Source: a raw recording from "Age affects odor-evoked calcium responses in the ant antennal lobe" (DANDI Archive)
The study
The authors image calcium in the antennal lobe of living clonal raider ants (Ooceraea biroi) and ask whether odour coding differs between young, nurse-like ants (about two weeks old) and older, forager-like ants (about two months old). Ants receive five general odorants, two alarm pheromones or paraffin oil solvent, with odours at 3% or 48%.

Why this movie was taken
It is one of many recordings in that comparison, not chosen for what it shows. A young adult worker (18 days; clonal line B, ie1-DsRed, ObirOrco-QF2, 15xQUAS-GCaMP6s) is given 48% 4-methyl-3-heptanone, an alarm pheromone, triggered from 2.4 to 7.4 s. GCaMP6s reports calcium in Orco-positive olfactory sensory axons in the glomeruli. Right antennal lobe, two-photon; up lateral, right anterior, though the picture may be rotated or mirrored. Top row: mean of 4 planes 25-70 µm deep; bottom: 4 planes 85-130 µm. Left: fluorescence; right: dF/F against the first 3 volumes (dark grey none, brighter a rise, darker a fall). 40 volumes, 1.21 s apart, 0-47.18 s; 0.385 µm pixels. Only 8 of 33 planes are used, so some glomeruli are missed. Planes are aligned in x and y only; depth motion can cause flicker or mottling, and bleaching is uncorrected.

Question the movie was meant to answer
Does calcium in the glomeruli change around the odour delivery, and if so where, when and for how long?

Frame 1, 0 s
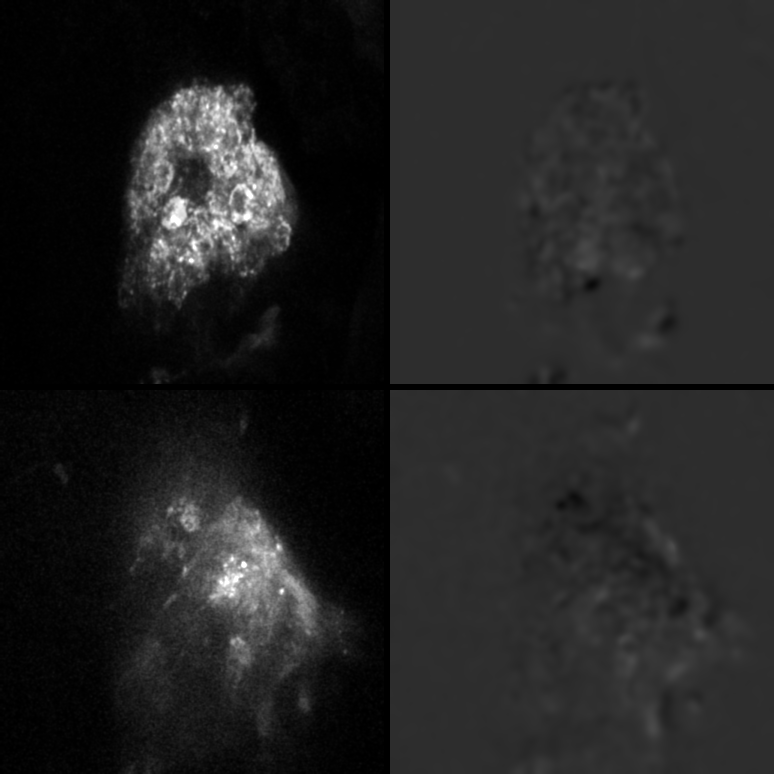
The antennal lobe is at rest, about two volumes before the alarm pheromone is triggered. This first relay for smell receives axons from sensory neurons in the antenna. Each neuron typically expresses one odorant receptor with the co-receptor Orco, and neurons sharing a receptor generally converge on one glomerulus, where they synapse onto projection neurons and local interneurons. Clonal raider ants have about 500 glomeruli. When an odour opens the receptor channels, spikes reach the axon terminals, calcium enters and GCaMP6s brightens, so this signal reports sensory input, not the lobe's output.

In the shallow planes the axon terminals form a packed cluster of glomeruli, some outlined as rings, probably because the axons fill the rim more densely than the core. The deeper planes show streaks that are probably axon bundles running in from the antennal nerve, with a few glomeruli among them. Brightness here reflects indicator level and axon density as well as resting calcium, so the brightest glomerulus need not be active.

No glomerulus stands out in dF/F. The faint mottling and paired light and dark edges fit slight tissue movement, and this volume is itself part of the baseline. The test is whether 4-methyl-3-heptanone recruits few glomeruli or many, and for how long.

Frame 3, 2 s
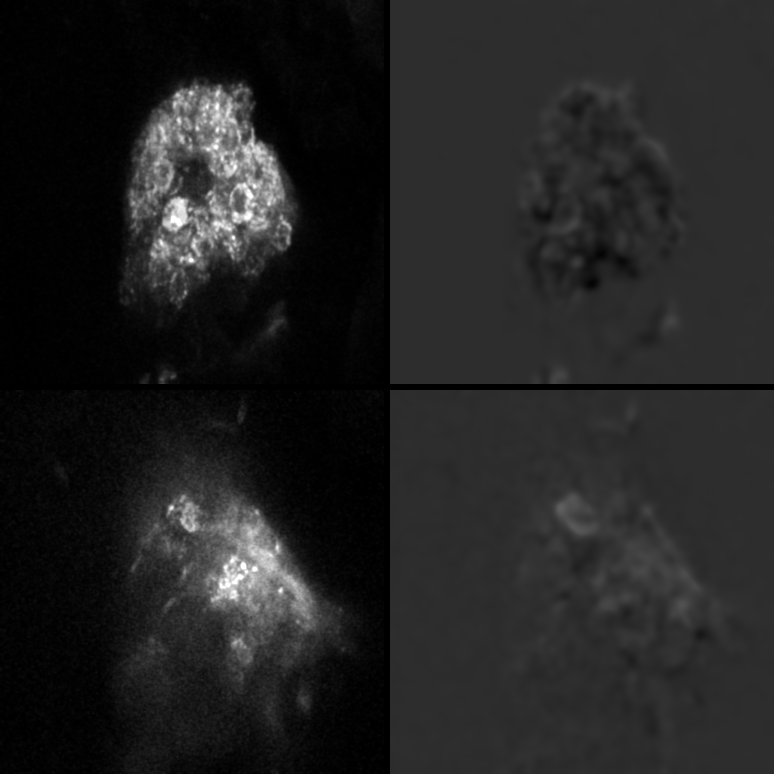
The sensory axons show no clear odour response yet, as this volume falls right at the trigger and the pheromone still has to travel to the antenna and open receptors. One glomerulus in the deeper planes now stands out as a complete, faintly raised ring, where it was slightly below baseline in the two earlier volumes. An early calcium rise in its terminals is possible, if odour arrived while the volume was being scanned.

Tissue shifting in depth is at least as likely. The beaded axon cluster and thin fibres in the deeper planes also change in sharpness and outline, while much of the shallow glomerular cluster dims in patches. Inhibition is a poor explanation for dimming this early and this patchy.

This volume is also one of the three that define the baseline, so any real rise is understated and the earlier two are pushed negative. The ring glomerulus becomes a candidate: a true response should persist or grow.

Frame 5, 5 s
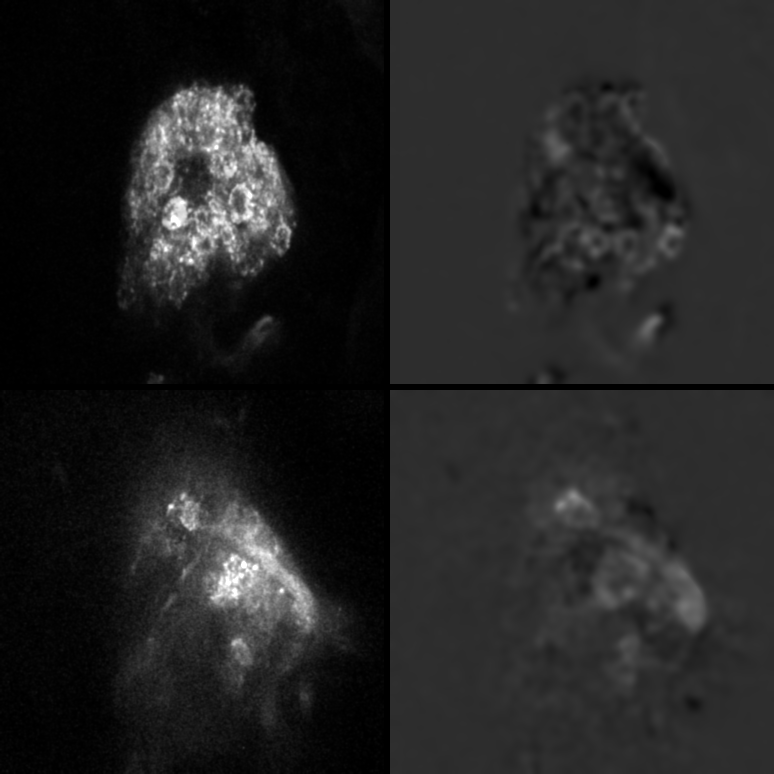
The antennal lobe begins to respond in particular places about 2.4 s after the pheromone was triggered. A glomerulus-sized patch on the margin of the shallow lobe, flat until about 4 s, has jumped to roughly 23% above baseline in one volume. That is what axon terminals do when spikes start arriving and calcium enters. In another trial of this ant with the same pheromone, the same patch also begins to rise in this volume, which random tissue movement would not reproduce.

Across the lobe, a region at the opposite margin is about 18% below baseline. Its decline was already visible at 4 s, before the patch rose, so odour-driven silencing is possible but its start is not cleanly tied to odour arrival.

In the deeper planes, the probable axon bundle rises by nearly 30%, the beaded cluster by about 10%, and an elongated structure beyond the cluster starts to brighten. The ring candidate dipped slightly at 4 s and is raised again. Movement is mixed in, shown by small shallow rings beside dark patches and a changing thin structure outside the lobe, but the lobe had shifted at least as much between the baseline volumes.

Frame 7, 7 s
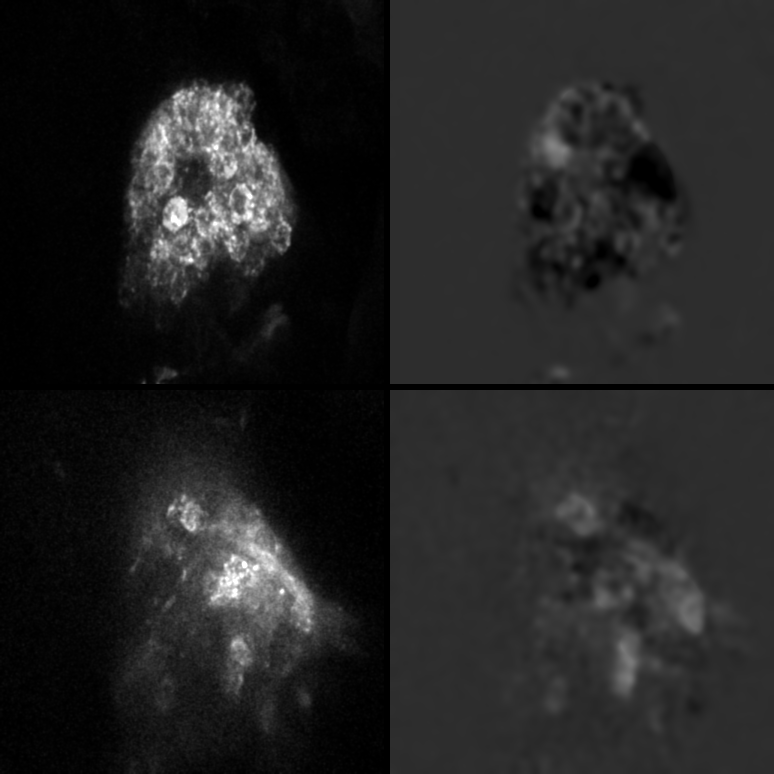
Near the end of pheromone delivery, the antennal lobe shows a sparse pattern of rising and falling glomeruli that is probably the odour response. The shallow marginal patch has climbed smoothly to about 42% above baseline. In the deeper planes, the elongated glomerulus or pair reaches about 37%, and a second, fainter spot at the same end of the lobe, farther from the axon bundle, reaches about 26%. Sustained calcium entry into axon terminals receiving pheromone-driven spikes explains this steady growth. The same structures rise during delivery in another trial of this ant with the same pheromone. The tip of the elongated structure also reveals more of its length, so tissue entering the planes adds to its rise.

Across the shallow lobe from the patch, a sharply bounded region has darkened by about 28%, and a smaller area below the patch by about 21%. Both also darken in the other trial, so a chance slide of tissue out of the planes is an unlikely cause. Reduced firing or presynaptic inhibition could lower resting calcium there; in fruit flies some odours inhibit sensory neurons and lower their glomerular calcium [PMC5676773]. Small shallow rings fade meanwhile, so movement continues around the response.

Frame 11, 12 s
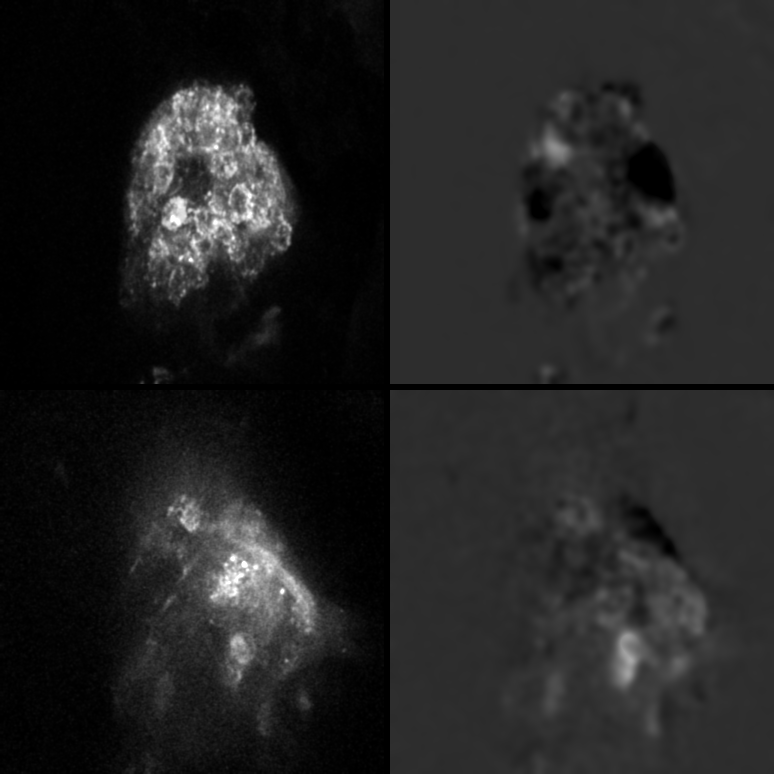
The antennal lobe stays in its odour-driven pattern nearly 5 s after pheromone delivery ended. The shallow marginal patch peaked at about 50% above baseline between 8 and 11 s and is still at 45%. The elongated deep glomerulus or pair is at about 55%, its highest so far, and the fainter deep spot beside it at about 50%. GCaMP6s alone should decay within a few seconds, so the axons are probably still firing, perhaps because pheromone lingers around the antenna. Responses outlasting the odour are known in fruit fly sensory axons [PMC5960692].

Movement is superimposed rather than the whole story. The tip of the elongated structure drops by half at 10 s and returns one volume later, while its body holds steady. The ring candidate stays bright until 11 s, then fades within one volume, as the dark band on the deep lobe margin lengthens.

The large shallow dark region has deepened gradually to about 33% below baseline, and the smaller one below the patch to about 27%. This smooth decline differs from the volume-to-volume jitter, and fits axons losing resting calcium better than tissue jumping out of the planes. Other dim areas, at the elongated structure's end, partly recover.

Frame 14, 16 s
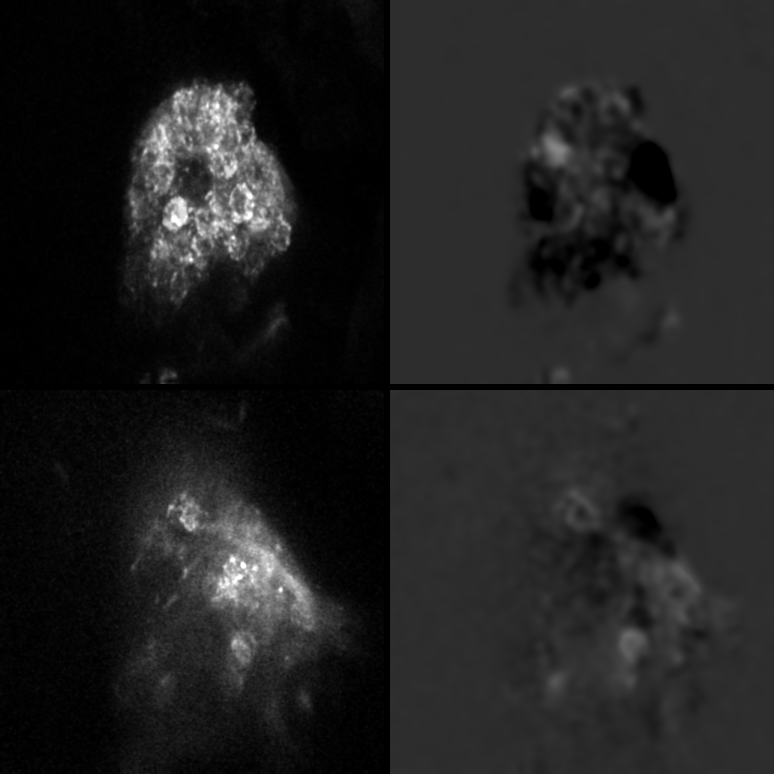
The antennal lobe keeps its pheromone pattern while the tissue jitters around it, more than 8 s after delivery ended. The shallow marginal patch declines only slightly, from about 46 to 42%. The elongated deep glomerulus or pair swings from about 40% to above 50% and down to 24%, while the fainter deep spot stays between 40 and 50%. Two separate places holding a rise this long fit continued firing in their axons.

The swings are too fast for GCaMP6s. At 13 s the elongated structure dims while the ring candidate brightens; by 15 s both have reversed, and at 16 s the elongated structure is shorter and a faint ring persists. Shallow glomeruli at that end of the lobe darken in patches at 13 s, partly recover, then darken more. Opposite changes at the two ends fit a brain tilting or sliding in depth, perhaps from muscle or haemolymph pumping.

The large shallow dark region goes on deepening slowly, to about 42% below baseline, and hardly follows this rocking. A progressive fall that ignores the tissue's back-and-forth motion is better explained by lowered resting calcium than by displacement, although nothing here shows how the axons would be silenced.

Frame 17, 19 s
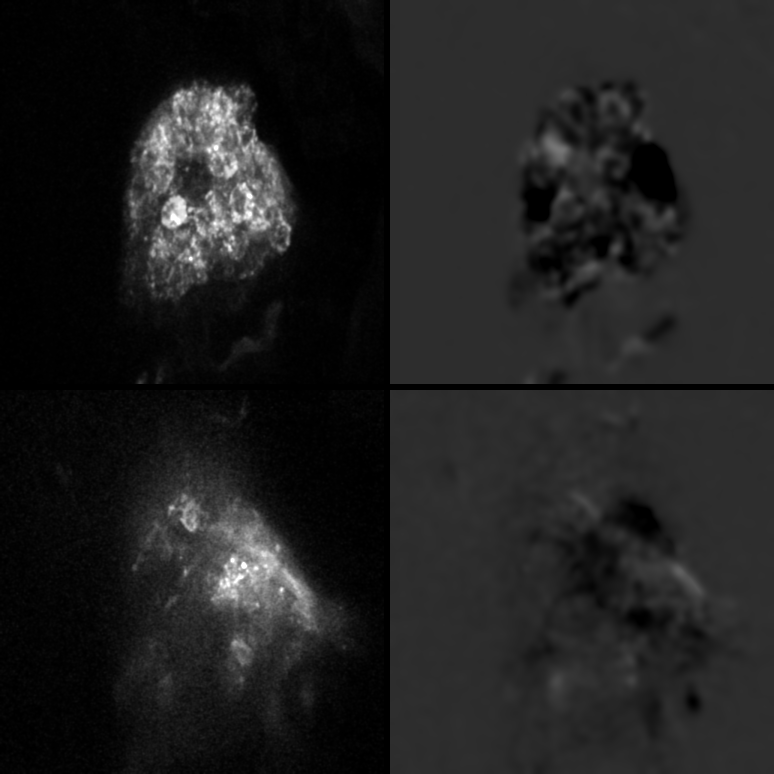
The deep response declines almost 12 s after pheromone delivery ended, and a lobe shift exaggerates its end. The elongated glomerulus or pair goes from about 31 to 25 and then 5% above baseline, while the fainter deep spot drops from about 52 to 28% and remains clearly raised. Falling calcium in these axons would lower both over several seconds. The abrupt last step of the elongated structure is partly displacement: its tip flares at 18 s and vanishes one volume later, the beaded cluster and axon bundle brighten and dim with it, and the structure outside the lobe changes form. In another trial of this ant with the same pheromone, the elongated structure declines more slowly and has no such collapse at this time.

The ring candidate also weakens at 19 s, so simple rocking between two ends is not enough; the displacement is probably more complex.

The shallow marginal patch passes through the shift with little disturbance, falling smoothly to about 34%, as expected from a slow decline in calcium. The large shallow dark region holds near 40% below baseline.

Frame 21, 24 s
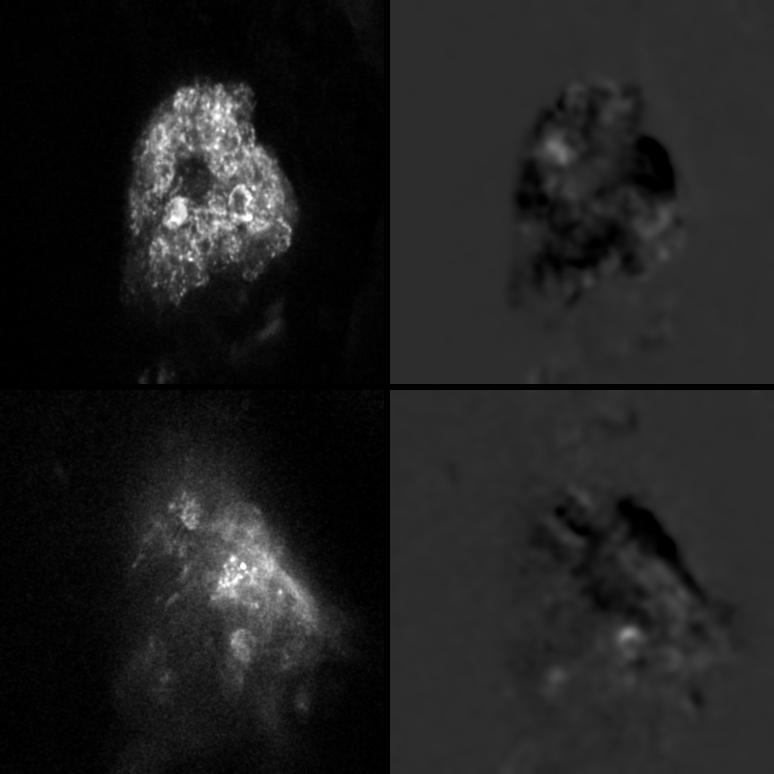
The antennal lobe shifts abruptly almost 17 s after pheromone delivery ended, while its odour-driven pattern goes on fading slowly underneath. From 21 to 22 s the beaded cluster and axon bundle brighten, the ring candidate partly returns and the elongated structure's tip rises; most of this weakens by 23 s. At 24 s the ring candidate becomes a dark core between bright edges, the deep marginal dark band lengthens and the elongated structure shows a compact bright end. Changes this quick, with outlines redrawn at both depths, fit displacement better than renewed firing. The shallow lobe agrees: its brightest glomerulus loses part of its profile while a neighbouring ring sharpens.

The shallow marginal patch keeps declining through this, from about 37 to 31% above baseline, so its response does not depend on where the tissue sits. The body of the elongated structure holds a small rise of about 10%.

The large shallow dark region lightens at 24 s from about 38 to 25% below baseline and changes outline. That single step comes with the shift, so neighbouring brighter tissue has probably moved into the planes; it is not evidence of recovery from inhibition.

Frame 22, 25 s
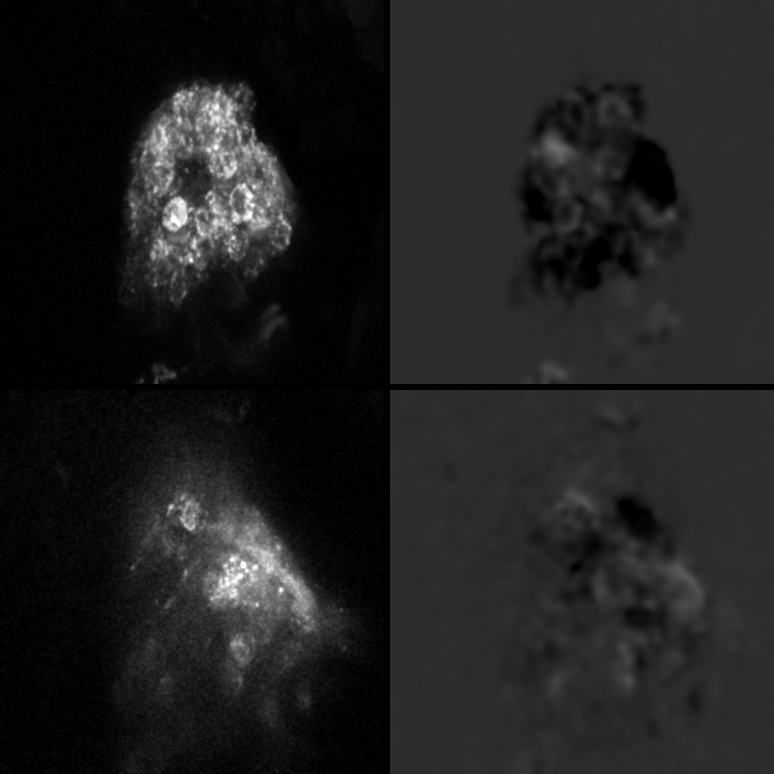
The antennal lobe swings back within one volume, nearly 18 s after pheromone delivery ended, and the response pattern re-emerges where it was. The large shallow dark region returns from about 25 to 35% below baseline with its earlier outline. Its lightening at 24 s was therefore displacement, and the lower signal beneath it never went away. The shallow marginal patch is almost unaffected, at about 29%. Calcium in these two groups of axons is probably still changed, one raised and one lowered.

Everything that jumped at 24 s jumps back. In the deeper planes, the elongated glomerulus or pair loses its compact bright end, while a fainter rise appears farther along it. The ring candidate regains a faint, fuller outline, the marginal dark band shortens and the axon bundle beside it brightens. The brightest shallow glomerulus regains a full round profile, several others sharpen into rings, and structures outside the lobe change form. Calcium would not redraw so many outlines at once. Shallow glomeruli near the elongated structure's end darken, as they have at other moments of this rocking.

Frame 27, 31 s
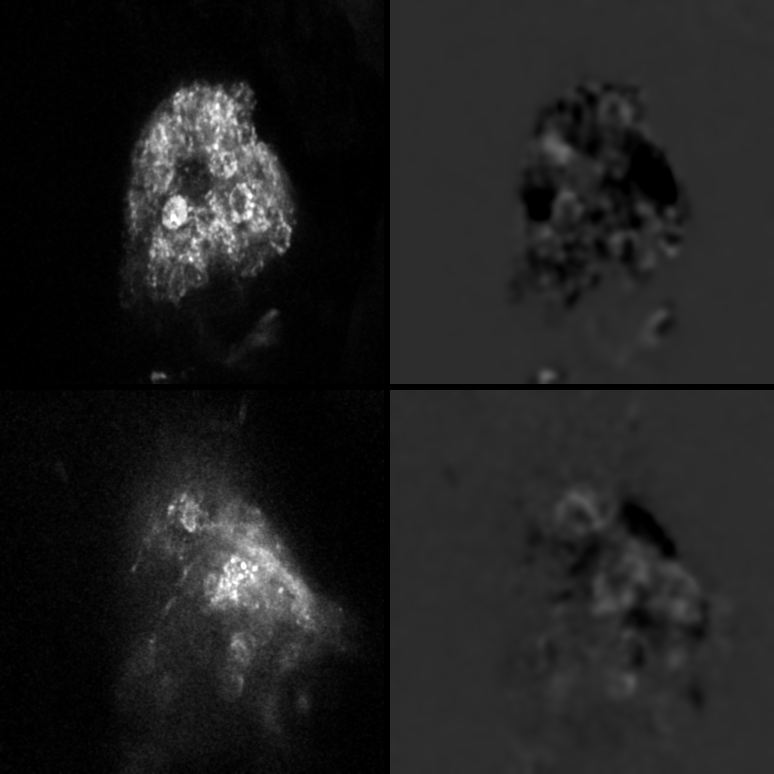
The shallow response persists about 24 s after pheromone delivery ended, with no sign of renewed odour input. The marginal patch stays between about 31 and 25% above baseline, roughly half its peak, as expected from calcium falling slowly. The deep responses have nearly ended: the body of the elongated structure is close to baseline and the fainter spot beside it is down to about 10 to 15%. Axons in different glomeruli thus leave the response at different rates, perhaps because their receptors release the pheromone or adapt differently.

The far tip of the elongated structure brightens at 27 s, fades at 28 s, doubles its brightness at 29 s and is faint again by 30 s. The beaded cluster and axon bundle also strengthen at 29 s. GCaMP6s would leave a longer tail after a burst, and the marginal dark band and the structure outside the lobe change shape over the same volumes, so tissue passing through the planes is the likelier cause.

Shallow glomeruli near the elongated structure's end partly recover, while the smaller dark region below the patch sharpens at about 40% below baseline. The large dark region holds near 38%.

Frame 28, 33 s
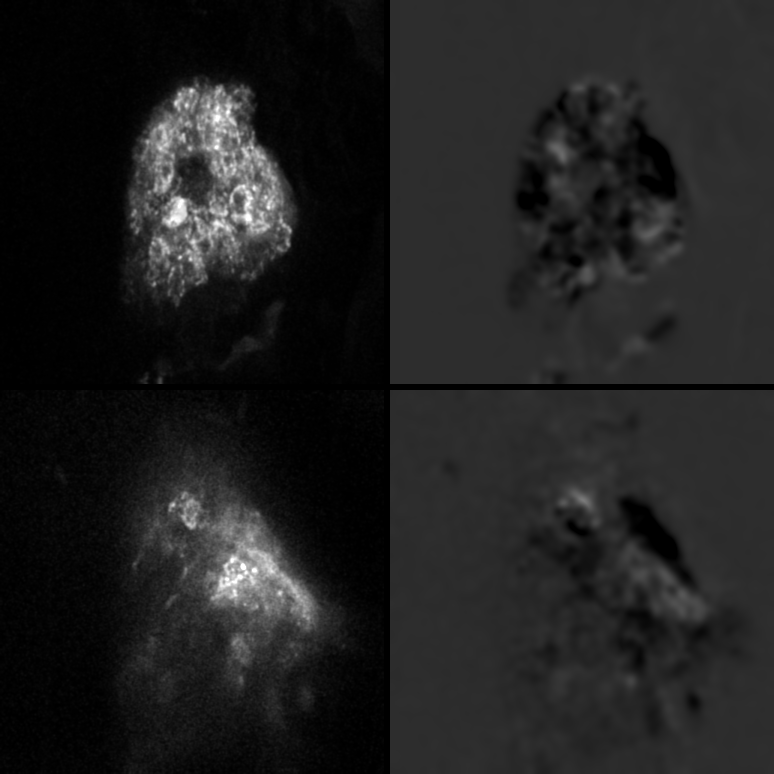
The antennal lobe jumps to another position within one volume, about 25 s after pheromone delivery ended, and largely revisits its 24 s arrangement. In the deeper planes, the ring candidate again splits into a bright edge and a dark core while the marginal dark band lengthens. In the shallow lobe, the brightest glomerulus again loses part of its profile, and the structure outside the lobe stretches into a longer, branched form. Axon terminals cannot change shape this way through calcium, so repeated displacement, probably from muscle or haemolymph pumping, is the better explanation. The match is incomplete: the elongated deep structure's end now fades as the axon bundle brightens along its length.

The large shallow dark region retreats along its inner edge, from about 38 to 21% below baseline, and glomeruli next to it brighten in the same volume. The same lightening accompanied the 24 s shift and reversed with it, so this is probably tissue sliding rather than release from inhibition. The shallow marginal patch changes little, at about 23%; a response that survives such a jump does not come from the jump.

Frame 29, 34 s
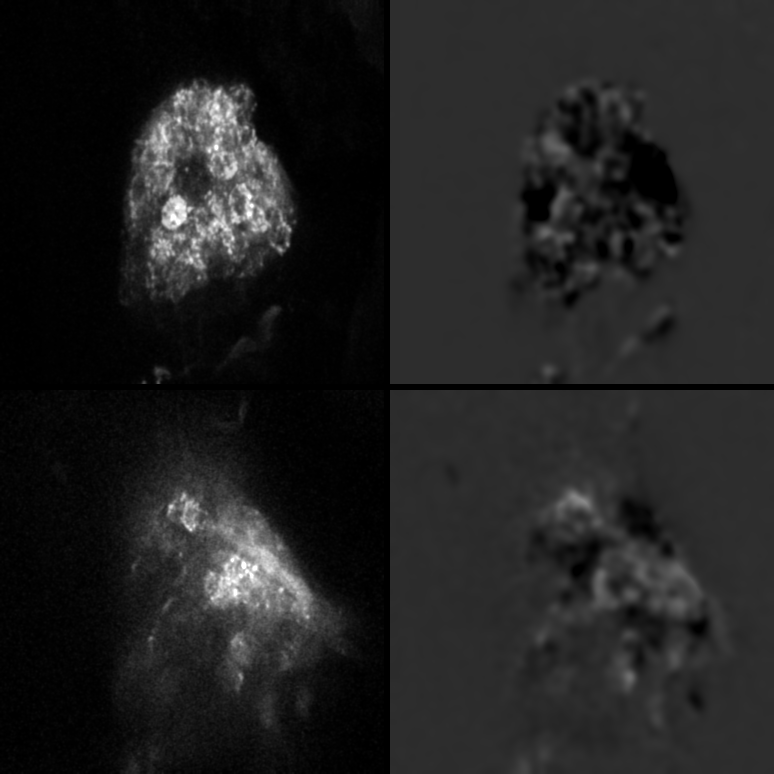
The antennal lobe swings back within one volume, about 26 s after pheromone delivery ended, undoing much of the jump at 33 s. In the deeper planes, the ring candidate loses its dark core and regains a fuller outline, the marginal dark band shortens and breaks up, and the beaded cluster shows more beads and a raised rim. In the shallow lobe, the brightest glomerulus recovers its full round profile and a neighbouring ring sharpens. This resembles the 24 to 25 s swing, except that the compact end of the elongated structure now brightens instead of darkening, so the brain probably does not retrace exactly the same path. A spontaneous burst could raise calcium in the cluster and axon bundle, but would not redraw glomeruli at both depths.

The large shallow dark region returns to about 40% below baseline and the glomeruli that brightened beside it darken, so their rise at 33 s was not lasting release from inhibition. Coming back twice to the same depth of darkness, it behaves like axons whose calcium has stayed low rather than tissue that has left for good. The shallow marginal patch keeps its slow course at about 24%.

